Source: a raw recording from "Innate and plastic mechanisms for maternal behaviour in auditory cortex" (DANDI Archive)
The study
The authors image calcium in auditory cortex neurons of female mice during tones, recorded pup distress calls and calls morphed in tempo, to ask how much sensitivity to pup calls is innate and how experience with pups and oxytocin shape it. 'Prototypical' calls have the most common interval between syllables.

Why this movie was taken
It is one of many recordings in the collection, not chosen for what it shows. Mouse OXTHALO-10 is a virgin female imaged in vivo 24 h after her first pup retrieval. Earlier, while she was co-housed with a mother and litter, slowed calls were played while her oxytocin neurons were inhibited with halorhodopsin. Here prototypical calls (j5b, j6b in the session name) and a non-prototypical call (j1a) were played; sound times are not stored. Two-photon, one grey panel: synapsin-driven GCaMP6f in neurons, brighter as calcium rises with firing. About 0.26 s per frame, 59.14 s, an excerpt from the middle of a longer recording (raw frames 636-869 of 1220). Running mean of 3 frames (0.8 s), light smoothing, fixed contrast, gamma 0.7; motion and bleaching not corrected. Scale and orientation not recorded.

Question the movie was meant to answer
Do neurons in this field change brightness during the recording, which ones, when, and are changes shared between cells?

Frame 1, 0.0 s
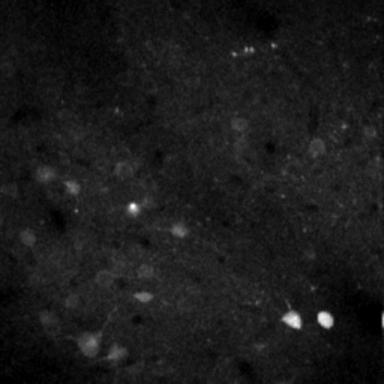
This is a patch of auditory cortex in a living mouse, where excitatory neurons and local inhibitory interneurons turn thalamic and cortical input into spikes. Spikes open voltage-gated calcium channels, and GCaMP6f brightens as it binds the calcium, rising within tens to hundreds of milliseconds and fading over roughly a second as the ion is pumped out. The synapsin promoter labels neurons broadly, so brightness alone does not identify cell type. The experiment asks whether cells respond to pup calls of common or altered tempo a day after this female first retrieved pups, and whether they do so together.

At the start, most visible neurons look quiet: several somata are faint discs or rings with darker centres, as expected when the sensor stays out of the nucleus, set in dim neuropil of fine axons and dendrites. One small soma is brighter than its neighbours and could be active, but a single frame cannot separate firing from high expression. The same applies to the two brightest neurons, a pair at the lower right, one with a thin process. They glow evenly right across the nucleus, which in other GCaMP work accompanies heavy expression and can distort calcium dynamics (PMC9699699), so they may report firing less faithfully, or be partway through a calcium transient. The dark gaps are probably vessels or unlabelled cells.

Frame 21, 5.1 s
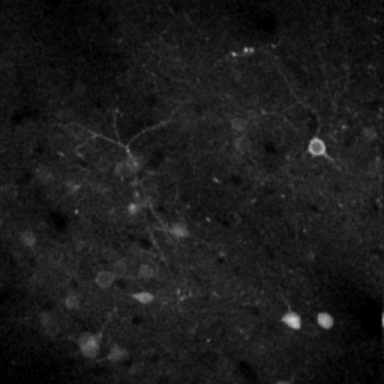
Separate neurons fire in brief, sparse bouts rather than the whole patch brightening together. A soma at the lower left lights up around 2.6 s and fades with a time constant near a second. Then, between 4.4 and 5.1 s, a previously faint neuron triples in brightness as a ring, its nucleus still dark, with calcium also rising in its thin processes. That fits a burst of spikes opening calcium channels in the soma and back-propagating into dendrites.

A forked dendritic arbor lights up in the same second, though the somata along it stay dim. It probably belongs to a cell outside this plane, and its signal could come from back-propagating spikes or a local dendritic spike. The coincidence may reflect shared input or chance; without sound times it cannot be called a call response.

The right cell of the lower-right pair loses nearly half its signal by 5.1 s along a smooth decay, with its outline unchanged, so it is probably clearing calcium from firing before the excerpt began. The small bright body and two fainter neighbours dim too. Other somata hold steady and the tissue barely moves here, so clearance is likelier than a focus shift.

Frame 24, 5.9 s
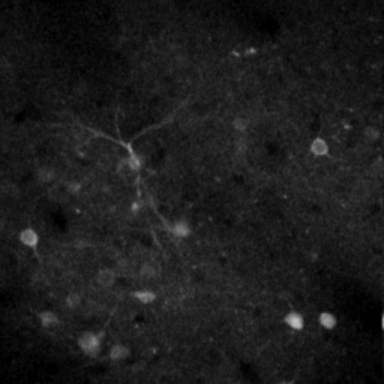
Activity passes to other neurons instead of spreading across the patch. As the ring-shaped neuron's calcium falls after its burst, a soma near the opposite edge of the patch, faint at 5.1 s, climbs steadily to 5.9 s. Calcium also becomes visible in its thin process, and the nucleus stays slightly darker, so this is probably a healthy cell firing a new burst. A fainter neuron below it brightens over the same interval, so the two may share input, though two cells rising once could be chance. The 0.8 s averaging blurs their exact order.

The forked arbor stays bright, and its branches converge on a small body that has brightened at their base. My earlier guess of a cell outside the plane is therefore weaker: the soma may lie here or just below. The tissue also shifts sideways and fine processes elsewhere vanish, so refocusing may account for part of the arbor's gain and the ring cell's loss. It less easily explains the large, localized rise in the edge neuron.

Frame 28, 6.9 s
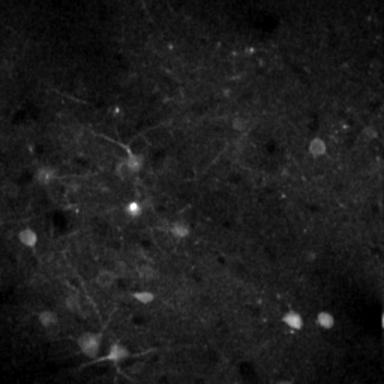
Several neurons gain calcium within about a second of one another, in a staggered order that fits shared input better than one uniform change of plane. The edge neuron peaks near 6.1 s and is already fading by 6.9 s. As it fades, the small body below the arbor brightens more than threefold, a lower-edge neuron nearly doubles and lights its horizontal dendrites, with thin branches rising nearby, and a faint soma between the edge neuron and the arbor brightens with its horizontal process. Spikes invading dendrites would load both compartments. The ring cell and the forked arbor meanwhile go on losing calcium, the ring cell along a smooth decay.

The tissue, displaced sideways near 5.9 s, is sliding back, and scattered puncta appear, so some fine structures are being exposed by movement. Yet the large lower-left soma, the left cell of the lower-right pair and the neuron above the spindle cell change by about a tenth or less. Somata about 10 µm across alter little over a few microns of depth, unlike boutons (PMC7318612), so a refocusing step is a poor explanation for two- to threefold gains. One cluster of rises cannot show that the cells are connected or that a call drove them.

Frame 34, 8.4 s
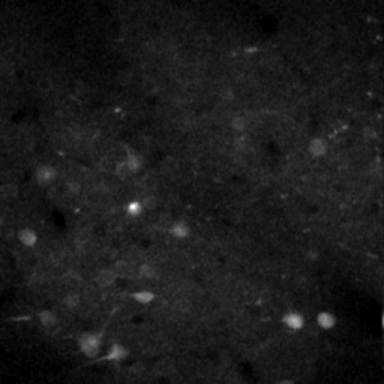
Neurons that have just fired now clear calcium, and no neuron shows a convincing new burst. The edge neuron, the ring cell and the forked arbor keep fading. The lower-edge neuron and the small body below the arbor both peak near 7.2 s and then decline, each losing roughly a fifth of its signal by 8.4 s. Their falls begin while the cells around them hold steady, so much of this is probably calcium being pumped out rather than a change of plane.

Thin dendrites go first: the oblique dendrites near the lower edge are nearly gone by 7.4 s, the lower-edge neuron's horizontal dendrites shorten by 8.2 s, and the arbor shrinks to a stub, while their somata persist. Thin processes can clear calcium faster than somata, though a small depth change would also remove them first.

The brightest part of the small body is clipped around its peak, so its early decline is hidden. It stays well above its level at 5.9 s, which sustained firing or slow clearance could explain. By 8.4 s the lower-right pair softens in outline, a sign of tissue movement. The right cell of that pair had already been dimming steadily, so its loss is not coordinated silencing.

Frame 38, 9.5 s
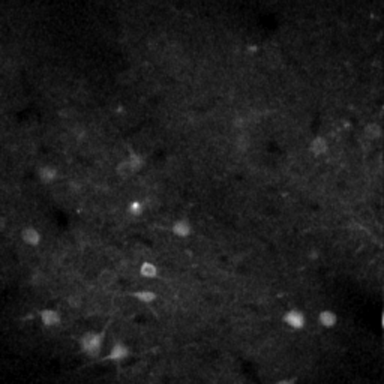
One neuron just above the spindle-shaped cell very probably fires a burst, the clearest new event since the movement began. Its soma is a faint disc through 8.7 s, edges up at 9.0 s, then brightens steeply to 9.5 s as a ring around a darker nucleus, as expected when calcium floods sensor-filled cytoplasm. The spindle cell barely changes and the faint somata beside it stay dim, so a focus shift alone is a poor explanation.

A soma at the lower left also brightens from about 9.2 s, more modestly. The two may share synaptic input, but the averaging blurs their order, and one coincidence cannot establish coupling or a call response. The lower-left cell's horizontal process fades while its soma rises, and thin dendrites appear under the spindle cell, so the plane is still shifting and its gain is less secure.

The small body below the arbor shrinks to a tighter core, which could be calcium clearance or refocusing.

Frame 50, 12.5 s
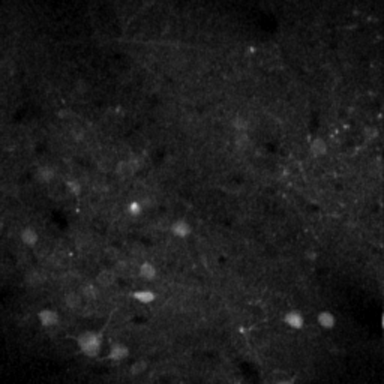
The neuron above the spindle cell completes a transient, which strengthens the reading of a real burst. Its ring peaks near 10.0 s, has lost about half its gain by 11.0 s and is a faint disc by 12.5 s, a smooth decay with a time constant near 1.4 s, as expected when pumps clear calcium and GCaMP6f releases it. The ring also fills in as it fades, so a shift off the nucleus may add to the loss.

The spindle cell brightens slowly from about 9 s, levels off near 11 s while its neighbour fades, and stays bright to 12.5 s. It may be firing in a longer, weaker bout, but its slow rise and shortening process leave refocusing possible. The two do not share a time course, while the lower-left soma falls alongside the ring cell.

The right cell of the lower-right pair continues its long decline and now has about a third of its starting signal. Fine dendrites appear briefly around 10.0-10.5 s. By 12.5 s, scattered puncta and thin processes, probably axonal boutons or dendrites, emerge in distant places together, which suggests a new plane more than synchronized activity. The small body below the arbor remains bright, favouring sustained firing or a high baseline over one brief burst.

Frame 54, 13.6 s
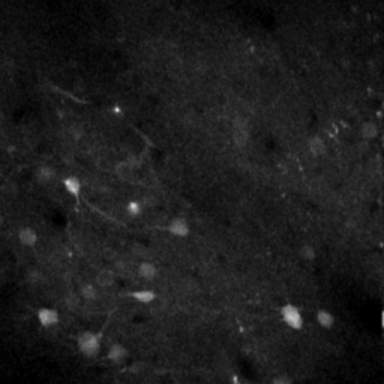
Two neurons on the left side of the patch gain calcium signal one after the other, but only the first rise separates reasonably well from movement. The lower-left soma brightens from 12.5 to 13.1 s while the large neuron beside it does not, then stays bright, so it has probably started a second bout. The process emerging from it at 12.8 s leaves some focus change possible.

The neuron to the upper left of the small bright body barely changes until 13.3 s, then brightens steeply by 13.6 s, together with its descending process and a long oblique one. A burst back-propagating into dendrites would fit. Its soma also turns from a faint wedge into a compact oval, however, just as the left cell of the lower-right pair enlarges, its partner shrinks and distant boutons smear. The section has probably moved into this cell, so its subsequent decay matters. The oblique process approaching a neighbour's dendrite does not establish a connection.

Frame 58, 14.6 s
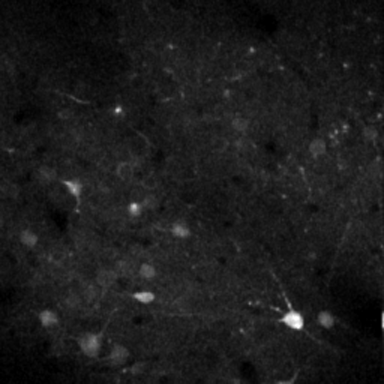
The left cell of the lower-right pair gains calcium signal strongly, and part of that is probably firing. Its soma changes little until about 14.1 s, then brightens to near saturation by 14.6 s, and beaded dendrites radiate from it while its partner holds steady. Spikes back-propagating into the dendrites could fill both compartments together. Many cortical interneurons have beaded, sparsely spined dendrites, but swelling in a stressed or overloaded cell can look similar, so the type stays open.

The plane also moves: by 14.3 s the soma has gone from an elongated oval to a rounder body, and distant puncta and fibres appear together. Some of the gain may therefore come from cutting through the cell's dendritic base, and its decay will be the test.

The upper-left neuron returns to a wedge and loses its oblique process and about a third of its brightness in that same step, so refocusing exaggerated its peak at 13.6 s. It does not fall back to its earlier level, however. With its wedge shape restored it is still about twice as bright as at 13.1 s and fades gradually to 14.6 s, so a real burst probably lies beneath the movement. The lower-left soma's drop in the same step is ambiguous.

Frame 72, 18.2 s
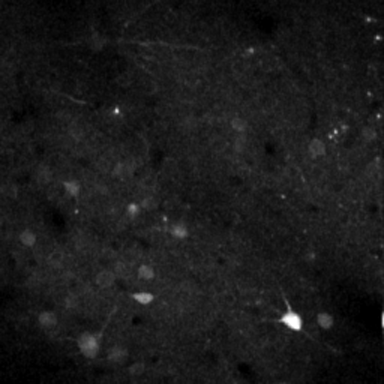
The left cell of the lower-right pair holds high GCaMP6f signal instead of clearing it, so one brief burst no longer explains its rise at 14.6 s. Its soma gets brighter by 15.1 s and its core stays clipped through 18.2 s, though the soma as a whole slips a little after 17 s. That is several times longer than a single GCaMP6f transient usually lasts. Prolonged firing could keep calcium entering faster than pumps remove it, but heavy expression or poor calcium control would look similar, and saturation hides any spike-related modulation.

Its dendrites do not follow the soma. The beaded branches toward the left fade, fine horizontal processes come and go around 16.9-17.7 s, and the ascending dendrite shortens to a smooth proximal stub. Faster dendritic clearance is possible, but the curved process in the upper left vanishes and returns over the same period while a long fibre appears near the top, so the plane is probably drifting. That makes the earlier beading weak evidence for an interneuron.

The wedge neuron clears its calcium smoothly by about 17 s, with a time constant near 1.4 s, which confirms that it fired. The pair's right cell goes on dimming slowly, and no other neuron starts a convincing burst, so the prolonged signal is not visibly shared.

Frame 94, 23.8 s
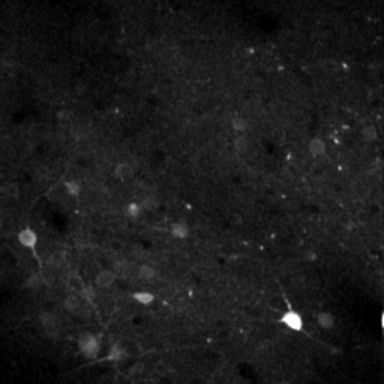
Neurons on the left of the patch fire in brief bouts, first one alone and then two together. The small bright body right of the wedge-shaped neuron, and below the forked arbor, nearly doubles at 19.2 s and is back near its earlier level by 20.0 s. The left cell of the lower-right pair, the large lower-left soma and the spindle cell all dip over exactly the same second, so a brief change of plane explains this better than a burst. The wedge neuron fires at 21.0 s, doubling with its descending process and then fading over the next second or two while keeping its wedge shape.

The clearest event comes last. The left-edge neuron, faint through 22.8 s, becomes a bright soma with a slightly darker nucleus and a lit dendrite by 23.8 s, as spikes invading the dendrite would produce. The lower-edge neuron gains signal in its soma and long processes at the same time, and the small bright body begins to rise too. The same three cells rose within a second of one another near 6-7 s, so shared input becomes more plausible, though two coincidences are still few and shifting puncta show that the plane drifts.

The lower-right cell recovers from its dip and is again saturated, about nine seconds after its rise, so high baseline calcium or expression becomes likelier, though sustained firing remains possible.

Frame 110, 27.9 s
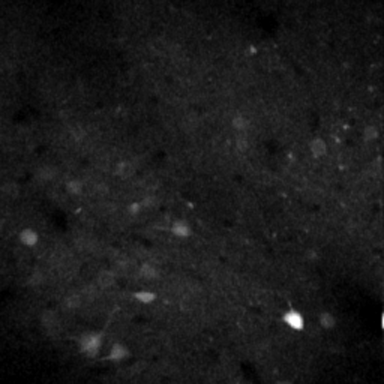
The left-edge neuron completes a calcium transient, which supports the burst inferred at 23.8 s. Its soma peaks near 24.3 s and then dims smoothly, with a time constant near 2.5 s. That is slower than a lone brief GCaMP6f transient usually fades, so a few later spikes may have kept adding calcium. Its dendrite shortens ahead of the soma, as expected if thin processes clear calcium faster. By 27.9 s the dendrite is gone and the soma is an even disc, but distant puncta fade too, so refocusing probably contributes to this last step.

The lower-edge neuron follows, peaking near 24.8 s at about three times its earlier brightness, and the small bright body makes a smaller rise that peaks at 24.3 s. The branching oblique dendrite above the lower-edge neuron lights up and fades with it. A similar dendrite appeared when this neuron brightened near 6.9 s, so it is probably this cell's own arbor rather than drift. Near 25.9 s the soma above the left-edge cell nearly doubles for about a second, a modest possible burst. A row of probable boutons beside the spindle cell also comes and goes, which either axonal firing or drift could produce.

The lower-right soma remains saturated while its dendrites shrink to a stub, so its persistent signal still does not follow its neighbours' transients.

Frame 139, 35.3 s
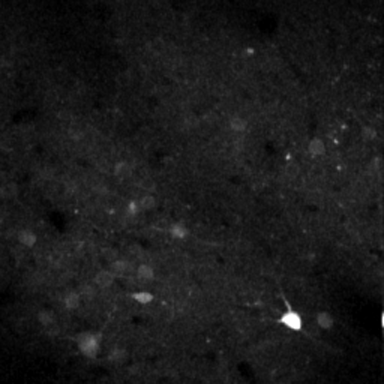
The left-edge neuron probably finishes clearing calcium from its burst, with no convincing new burst elsewhere. Its soma fades slowly from 27.9 to 35.3 s, and the smaller neuron beside the large lower-left cell also dims and loses its process.

The lower-right neuron helps separate clearance from refocusing. Its dendrites reappear by 29.2 s, shrink to a stub at 32.8 s and return by 34.1 s, while its soma stays saturated. At 32.8 s the tissue has also shifted back toward its 27.9 s position, so this cycle is mostly movement rather than dendritic calcium. Yet both fading neurons remain dimmer at 32.8 s than at 27.9 s in this similar view, which favours real calcium loss. Their shared decay does not show that they fired together.

A cluster of compact puncta on the right, possibly boutons, brightens to about 31.7 s, dips and partly recovers. Axonal firing is possible, but the dip coincides with the same shift. About twenty seconds of saturation makes high baseline calcium or expression increasingly likely in the lower-right soma.

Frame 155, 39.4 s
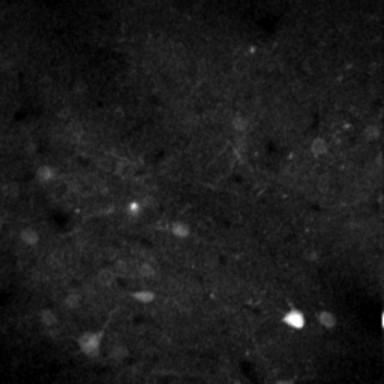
Several separated neurons gain calcium almost together near 38.1 s, a candidate for shared activity. A neuron above the left-edge cell, rising slowly from about 36.6 s, lights up with long branching dendrites, as expected when a burst back-propagates. In the same sample the right cell of the lower-right pair nearly doubles and shows a ring, the small bright body right of the wedge neuron brightens, and short process segments appear near the centre.

The saturated lower-right soma and its ascending dendrite look much as they did at 35.3 s, so a large focus change is an unlikely sole cause. By 38.7 s the new dendrites and the ring are already fading in that similar view, which favours calcium clearance. Common synaptic input could explain the coincidence, but one event without sound times cannot show a call response.

A smaller pairing came first: near 35.8 s the small bright body about doubled while a small lower-left soma rose by half, and both then faded over a second or two with the tissue steady.

The small bright body instead keeps rising to 39.4 s, more than doubling from 37.6 s. It also becomes rounder while fine fibres appear elsewhere and other dendrites shorten, so its last gain may be partly refocusing.

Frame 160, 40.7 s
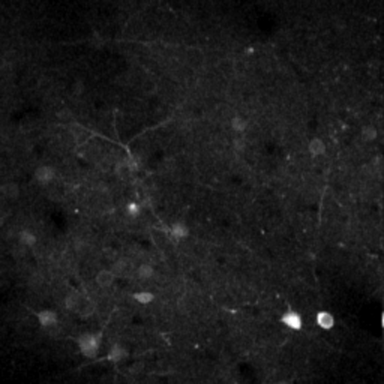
The right cell of the saturated lower-right pair very probably fires a strong new burst. Its soma changes little until about 39.7 s, then more than doubles by 40.7 s as a bright ring, while its saturated neighbour stays roughly the same size. The nucleus stays darker than the ring but is now brighter than the whole soma was at 39.4 s, so moving to a section through the nucleus cannot easily explain the rise. A long thin process above it, possibly its ascending dendrite, appears from about 40.2 s.

The lower-left neuron probably joins in slightly later. Its soma more than doubles from 40.2 to 40.7 s with a lit process, while the large soma next to it does not change. The forked arbor above the small bright body roughly doubles over the same second, and the lower-edge neuron brightens a little. These staggered rises allow shared input. However, the tissue shifted sideways near 39.3 s, and a horizontal fibre at the top and scattered puncta emerge together, so part of the gain in fine processes is probably refocusing. The animal's own movement could also be what links the cells.

The neuron above the left-edge cell fades, so its activity does not extend into this bout.

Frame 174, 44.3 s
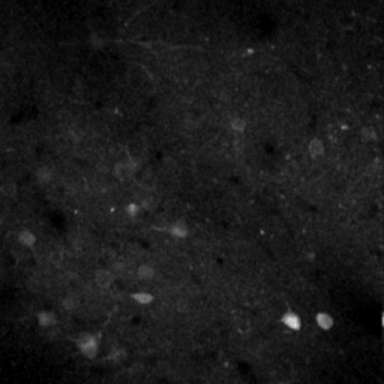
Two neurons complete calcium transients, which supports the bursts inferred at 40.7 s. The right cell of the lower-right pair loses signal from its cytoplasmic ring quickly to about 42.0 s, then more slowly, with an overall time constant near 4 s. By 44.3 s the soma is an evenly filled disc while the nucleus has changed little. Sensor in the nucleus could explain this: spikes raise cytoplasmic calcium more, making a ring, and clearance brings the compartments level. The lower-left neuron peaks near 41.2 s, at more than three times its level a second earlier, with processes lit on opposite sides, and then fades smoothly to about half its peak by 44.3 s while the large soma beside it stays constant.

The left cell of the pair leaves its plateau. It steps down near 42 s and is no longer saturated after that, then declines slowly. A small tissue shift adds to the step, but with its outline and ascending stub similar afterwards, some calcium loss is plausible, so the plateau was probably not fixed by expression alone.

The left-edge neuron rises by about half around 43.0 s with a short process and fades again, possibly a small burst. The forked arbor collapses by 42.0 s and partly returns at 43.8 s, while the top fibre reappears at 44.3 s, so drift continues.

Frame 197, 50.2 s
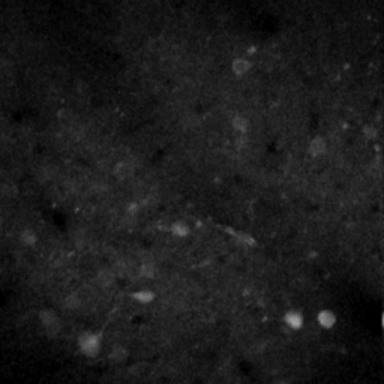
A neuron near the upper edge very probably fires, while the left cell of the lower-right pair goes on losing calcium. The upper cell is invisible through 47.1 s, appears by 48.1 s as a ring around a dark nucleus and peaks at 48.6 s. It has given back over half of that rise by 49.7 s, then brightens again at 50.2 s, so it may be starting a second burst. Because the lower-right pair keeps much the same outlines up to 49.2 s, refocusing is a weaker explanation for the first one.

The left cell of the pair falls by more than a third over this interval. Calcium extrusion now probably exceeds entry, so its long plateau looks more like sustained firing or slow calcium handling than fixed expression. Its partner fades slowly to 49.7 s, then jumps by about half at 50.2 s. The pair also becomes rounder and the stub weaker in that step, so the plane has shifted and this rise needs its later course to judge.

At 49.2 s, oblique and branching dendrites between the centre and this pair light up about half a second after the upper cell's peak. A burst could have invaded an arbor, but its parent soma is not evident. By 50.2 s most have faded, and the shift means that their decay cannot confirm firing.

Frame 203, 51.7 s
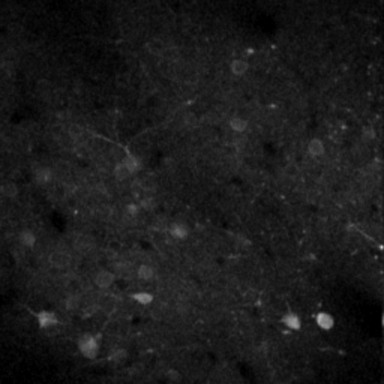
Three neurons fire in close succession. The right cell of the lower-right pair, already rising at 50.2 s, goes on brightening to a plateau from about 51.2 s, at nearly twice its 49.7 s level, with its cytoplasm up more than its nucleus. Its outline returns to its earlier angular form and its neighbour dims slightly, so this is very probably a new burst rather than refocusing. The upper-edge neuron brightens again to a second peak at 50.7 s, slightly above its first, then fades.

A lower-left neuron beside the large soma fires last. It stays a faint disc through 50.9 s, then more than doubles by 51.7 s while processes on opposite sides of the soma light up, as expected if spikes carry calcium entry into its dendrites. The large neighbour does not brighten.

The forked arbor lights up between these rises and dims slightly by 51.7 s. The arbor, the right cell of the pair and the lower-left neuron also brightened within about a second of one another near 40-41 s, so shared input is plausible. Both episodes follow a sideways tissue shift, however, here between 50.2 and 50.9 s, when faint ringed somata and distant puncta also emerge. The arbor's onset may be partly refocusing, and the animal's movement or arousal could be the common cause.

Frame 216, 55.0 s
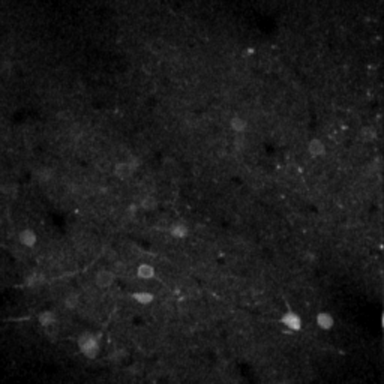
Three neurons gain calcium in turn, not together. The left-edge neuron stays faint at 52.2 s, then nearly doubles by 53.0 s with a descending process, while the nearby spindle cell holds steady, so a burst invading its dendrite is likely. Its process fades by 55.0 s, ahead of its soma, as in its earlier transient.

The left cell of the lower-right pair brightens again from about 53.5 s and gains roughly half by 55.0 s, while its partner fades smoothly after its burst at 51 s. Their opposite changes favour renewed calcium entry in one and clearance in the other, though the stronger stub and vanished puncta suggest some depth shift.

The neuron above the spindle cell fires last: a faint disc through 54.5 s, it becomes a bright ring around a dark nucleus by 55.0 s, with a thin process leaving it. This repeats its 9.5 s burst, again without the spindle cell.

The lower-left neuron has lost most of its gain by 54.0 s, supporting its burst at 51.7 s. A long oblique dendrite nearby emerges at 53.3 s without a clear parent soma, and drift could have exposed it.

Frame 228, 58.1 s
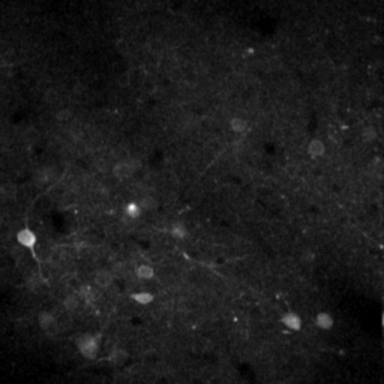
Two separate cells gain calcium almost together, the strongest case for shared activity so far. The left-edge neuron stays faint through 57.1 s, edges up with its descending process at 57.6 s, then brightens more than threefold by 58.1 s with processes leaving both ends of its soma, as back-propagating spikes would produce. The small bright body right of the wedge neuron follows nearly the same course, from a faint spot to near saturation. These two also rose close together near 6-7 s, with the edge neuron leading, and near 24 s, so the pairing recurs. Branching dendrites near the centre also light up, without an evident parent soma. The lower-right pair keeps similar outlines and neither cell brightens, and the spindle cell drifts up only slightly, so refocusing alone is unlikely, though new puncta suggest some drift. Common input is plausible, but the averaging hides the order within this event and sound times are missing.

The neuron above the spindle cell peaks near 55.6 s and becomes a faint, even disc by 58.1 s. This repeats its earlier ring-to-disc decay, supporting a burst followed by calcium clearance, again without a matching change in the spindle cell.

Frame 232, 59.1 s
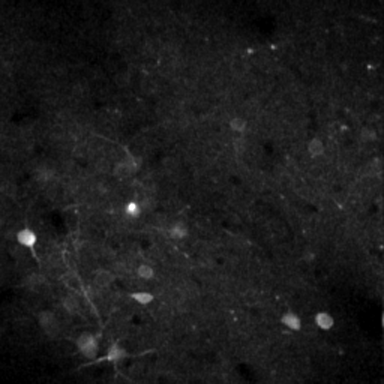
The lower-edge neuron, to the right of the large soma, probably fires again just after the left-edge neuron. It starts brightening at about 58.1 s, its horizontal processes are lit on both sides by 58.6 s, and by 59.1 s its soma has tripled. The lower-left neuron that burst at 51.7 s stays dim on the other side of the large soma. A long branching dendrite rising from this region lights up progressively to 59.1 s. A similar dendrite appeared when the lower-edge neuron brightened near 6.9 and 24 s, so it probably belongs to this cell.

The left-edge neuron, the small bright body and the lower-edge neuron have thus risen within about a second of one another three times, which makes common input plausible, though not a connection.

The right cell of the lower-right pair then becomes a brighter ring around a darker nucleus by 59.1 s, rising by about half. Its neighbour keeps its outline and does not brighten, so a new burst is likely, though its decay is not recorded.

The left-edge soma and the small bright body stay high while the former's processes and the central dendrites fade, through faster clearance, drift or both. The forked arbor and distant puncta emerge, favouring some drift. The movie ends with mostly sparse firing, some of it recurring in the same cells together, and no demonstrable call response.

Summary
Neurons in this patch of auditory cortex turn synaptic input into spikes. Spikes let calcium in, GCaMP6f reports it, and pumps clear it, here with time constants of about one to four seconds in most cells. The neuron above the spindle cell shows the cycle best, becoming a bright ring at 9.5 s and fading by 12.5 s, then repeating this at 55.0-58.1 s. The left-edge neuron fired around 6, 24, 53 and 58 s, often with a lit dendrite that faded before its soma. The left cell of the lower-right pair rose to saturation by 15 s, held it with brief dips to about 41.5 s, declined, rebrightened at 53.5-55 s and was dim at the end. Its partner spent the first 20 s losing an initially high signal, rose slightly at 38 s, then burst at 40.7 and 51 s and probably at 59.1 s. Drifting tissue repeatedly exposed and hid thin processes and boutons, which are weak evidence of firing. It also inflated the wedge neuron's peak at 13.6 s, but that cell's slow fade afterwards, and a cleaner event at 21.0 s, show real bursts.

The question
The movie answers this in part. Individual neurons clearly change brightness: the cell above the spindle neuron (9.5, 55.0 s), the left-edge neuron (6, 24, 43, 53, 58 s), the right cell of the lower-right pair (40.7, 51 s), the lower-left neuron (9.5, 13, 41, 52 s), the lower-edge neuron (7, 24.8, 59 s), the upper-edge neuron (48.6, 50.7 s) and the wedge neuron (14, 21 s). Most events are sparse, but some are shared. The left-edge neuron, the lower-edge neuron and the small bright body rose within about a second or two of one another near 6-7, 23-25 and 57-59 s. The forked arbor, the lower-left neuron and the right cell of the pair did so near 40-41 and 50.5-52 s. Both groupings exceed what shifting the traces in time produces, yet the groups were chosen after seeing the movie and the events are few. Several, including both of the second group, accompany a tissue shift, so the animal's movement or arousal could link them. Averaging blurs fine order. Without sound times, the movie cannot show call responses, tempo preference, or any effect of pup experience or oxytocin.

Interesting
1. The left cell of the lower-right pair holds a plateau of some 26 s while its partner changes separately. Evenly filled cells in two other recordings of this mouse also stay high for many seconds, so this may be a trait of such cells. Sustained firing, slow calcium handling or heavy sensor expression could explain it, and a lasting small change of plane between about 14 and 40 s may contribute. The plateau is fairly certain, its cause is not. Targeted electrical recording, an interneuron marker and lower-gain imaging would help.

2. Distant neurons fire together repeatedly while close neighbours do not: the left-edge, lower-edge and small bright cells recur as a group, but the ring cell bursts twice without matching changes in the spindle cell, whose bright, even fill may hide small signals. Shared call-driven input, a local ensemble or arousal could group the cells. I am moderately confident. Motion-corrected traces aligned to call times and running, then paired recordings, could test this.

3. Central dendrites light up without an evident parent soma at 49.2 and 58.1 s. They could carry back-propagating spikes from cells at other depths or local dendritic spikes. Confidence is low because drift could expose them. Fast multi-plane imaging with a calcium-independent structural marker would separate these possibilities.

